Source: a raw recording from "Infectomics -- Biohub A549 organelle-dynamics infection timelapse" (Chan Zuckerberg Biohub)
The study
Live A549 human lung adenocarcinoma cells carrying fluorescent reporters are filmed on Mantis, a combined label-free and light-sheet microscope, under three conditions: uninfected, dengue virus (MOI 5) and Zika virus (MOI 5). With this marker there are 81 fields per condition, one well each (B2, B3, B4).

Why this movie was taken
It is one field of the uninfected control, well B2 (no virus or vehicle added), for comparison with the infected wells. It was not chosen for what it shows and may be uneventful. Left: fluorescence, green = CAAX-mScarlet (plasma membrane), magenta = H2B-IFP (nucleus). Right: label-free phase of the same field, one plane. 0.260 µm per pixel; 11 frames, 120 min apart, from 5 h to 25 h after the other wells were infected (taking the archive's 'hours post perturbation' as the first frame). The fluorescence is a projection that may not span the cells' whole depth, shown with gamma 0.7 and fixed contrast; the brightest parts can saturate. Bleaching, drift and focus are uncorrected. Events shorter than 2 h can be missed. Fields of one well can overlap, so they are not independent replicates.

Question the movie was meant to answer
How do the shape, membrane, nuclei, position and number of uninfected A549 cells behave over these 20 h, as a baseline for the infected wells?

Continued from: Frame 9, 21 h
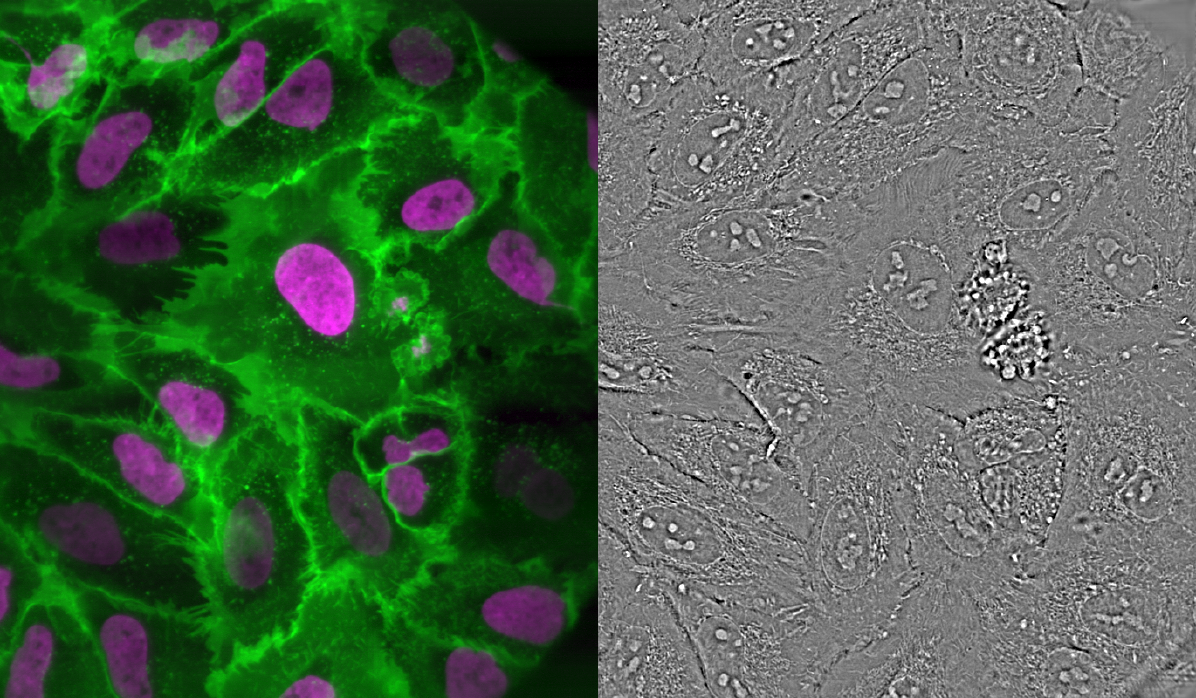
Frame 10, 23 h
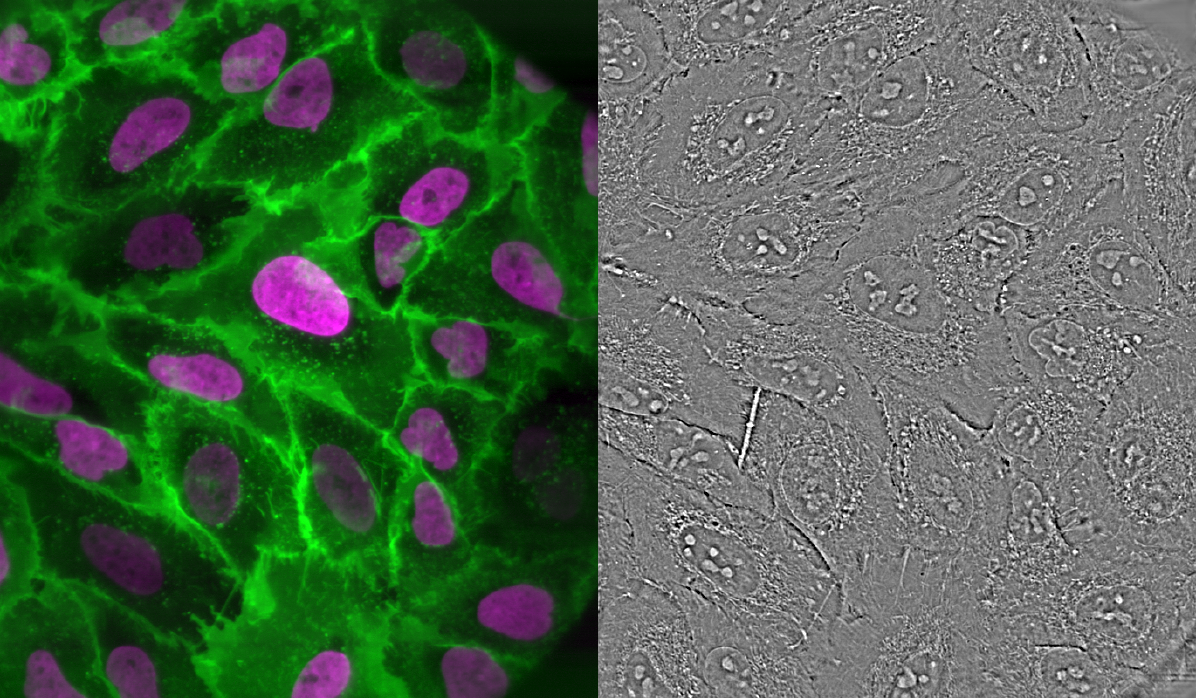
The sheet has gained cells, and the daughters of the latest divisions are settling into it. The two blebbed bodies beside the bright nucleus are gone, and two small nuclei with decondensed chromatin and nucleoli lie on either side of their former site, in flattened, membrane-bounded cells. The lobed-nucleus cell therefore probably divided, its daughters respreading within two hours as cortical contraction relaxed. Their combined H2B exceeds what the projection showed in the rounded bodies several-fold, as expected if flattening brought their chromatin back into view. Death followed by two neighbours moving in is less likely, so no death is evident.

The other new pairs are also settling. The daughters below the bright nucleus have moved apart, from about 19 to 34 µm between nuclear centres. Between them phase shows a straight bright strand some 20 µm long with a central thickening, perhaps a stretched cytokinetic bridge, although CAAX shows no clear matching line. Farther right, the dumbbell nucleus has become compact and lobed as its cell spread, so that distortion was partly reversible.

The dim-nucleus cell has lost its comb-like margin, its border with the bright-nucleus cell is smoother, and its nucleus is again indented.

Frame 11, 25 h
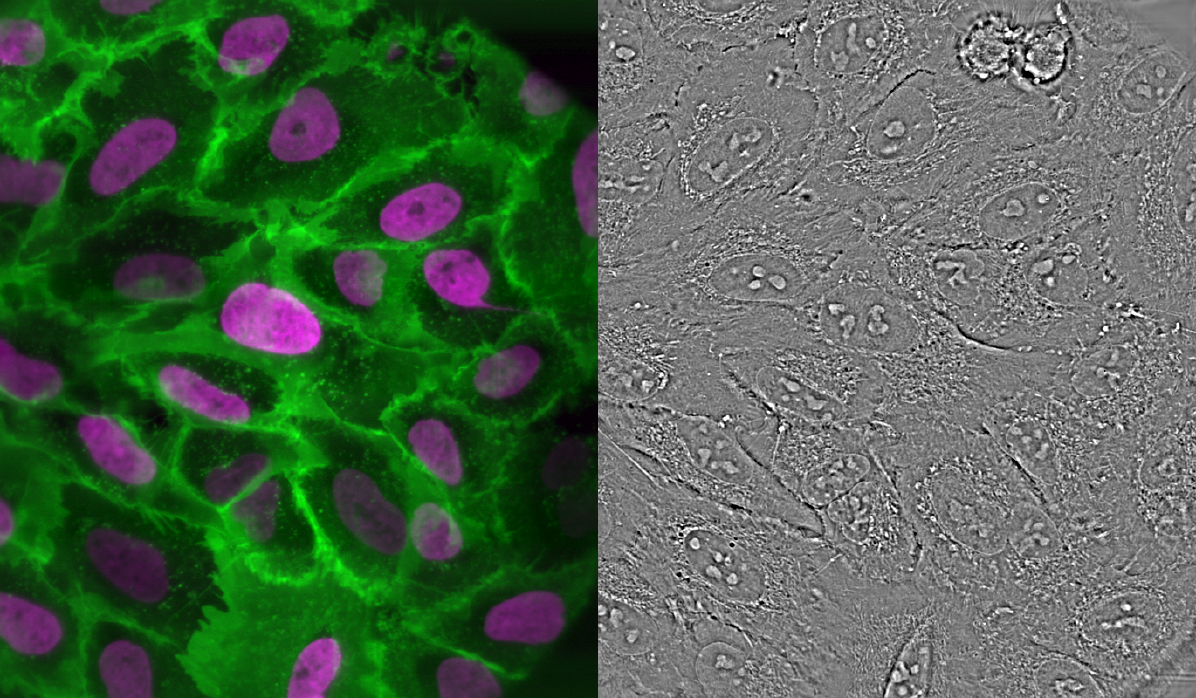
The confluent sheet is still dividing at the last time point. Below the bright nucleus, one faint oval nucleus has been replaced by two smaller ones, each with nucleoli, pressed against a new straight membrane boundary. Their summed H2B matches that of the single nucleus at 23 h, so they are probably daughters whose mitosis fell between frames. At the upper right, a flat interphase cell has become two blebbed, phase-granular bodies with little H2B in the projection. The similar pair at 21 h was followed by two flattened cells, so this is probably late cytokinesis, with rounded daughters lying partly outside the projection; apoptosis cannot be excluded without a later frame.

The lobed-nucleus cell's daughters keep dispersing, from about 31 to 46 µm apart. Between them a cell has migrated about one nuclear length toward the bright nucleus, and its nucleus trails a chromatin point and thread. This is the same nucleus that carried the tail from 9 h, so the tether has outlasted repeated turns and travel; the earlier reading of a chromatin bridge, perhaps now broken, fits better than fresh squeezing. Near the upper border two touching nuclei have separated, one a daughter of the 17 h mitosis and the other an unrelated neighbour. The dim nucleus has smoothed again. Without virus, these cells closed their gaps, then kept moving and dividing, with no confirmed death.

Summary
This uninfected A549 population closed its gaps by spreading and migration, then kept rearranging and dividing as a continuous sheet. At 5 h CAAX-mScarlet showed ruffled, fibre-bearing margins around a large gap, and H2B-IFP showed one cell in telophase and one probably in prometaphase. By 7 h their probable daughters had flattened into the space. Open area, about 13% at 5 h, changed little from 7 to 9 h (about 9%), then fell to about 3% at 11 h as broad lamellae, probably actin-driven, advanced; by 15 h the sheet was essentially confluent. Contact did not halt movement: cells kept exchanging neighbours, while nuclei rotated, indented and smoothed, probably under changing forces from neighbours and adhesions. Division also continued. Border cells with condensed chromatin at 7 and 9 h had each probably divided by the next frame, a cell in mitosis at 17 h had probably divided by 19 h, three further divisions are likely around 21 h, and two more around 25 h. The blebbed bodies at 21 h were probably daughters in late cytokinesis, since two flattened cells replaced them by 23 h. Division therefore adds cells while neighbouring membranes keep the sheet nearly continuous.

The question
The movie answers partly. Shape and position are clearest: cells change from gap-bordering and ruffled (5 h) to a contacting sheet (15 h), yet stay motile to 25 h. Membranes form lamellae, combs and tethers that come and go within hours. Interphase nuclei remain mostly smooth with clear nucleoli, and most distortions reverse; one chromatin thread does not. Visible nuclei rise from about 22 at 5 h to about 33 at 25 h, but cells crossing the borders make this a poor measure of growth. Condensed mitotic figures at 5, 7, 9 and 17 h establish division; most later divisions are inferred from new pairs. No death was confirmed, although the 25 h bodies are unresolved. One field gives no rates, and bleaching limits intensity comparisons.

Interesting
1. The dim paired nuclei travel together from 5 h to 25 h without dividing, and one carries a small chromatin bud. This suggests a binucleate cell from failed cytokinesis or fusion; their H2B signal also fades far more than in tracked neighbours, for unknown reasons. I am fairly confident of binucleation, but not of arrest: in another field of this well, a cell with paired nuclei formed one metaphase plate and divided. DNA-content staining, a FUCCI reporter and p21 staining would test it.

2. One nucleus carries a chromatin tail or thread in every frame from 9 to 25 h. The thread is 40 µm or longer at 9 and 11 h, and at 17 h it appears to reach a nucleus at the field's edge. This favours a chromatin bridge; induced bridges in other cells persist into interphase with a median life of about 10 h and break under actomyosin force (PMC7347108). The shorter thread after 17 h may mean breakage or loss from view. Confidence is high that the tail persists and moderate that it is a bridge. Minute-scale, wider-field imaging with a nuclear-envelope or BAF marker, and ROCK inhibition, would test it.

3. Blebbed, phase-granular pairs with little H2B in the projection (21 and 25 h) may be dividing cells that mimic death, which could inflate death counts in infected wells. The 21 h case is likely, the 25 h one less certain. Full-depth imaging every few minutes with a caspase-3 reporter would decide.

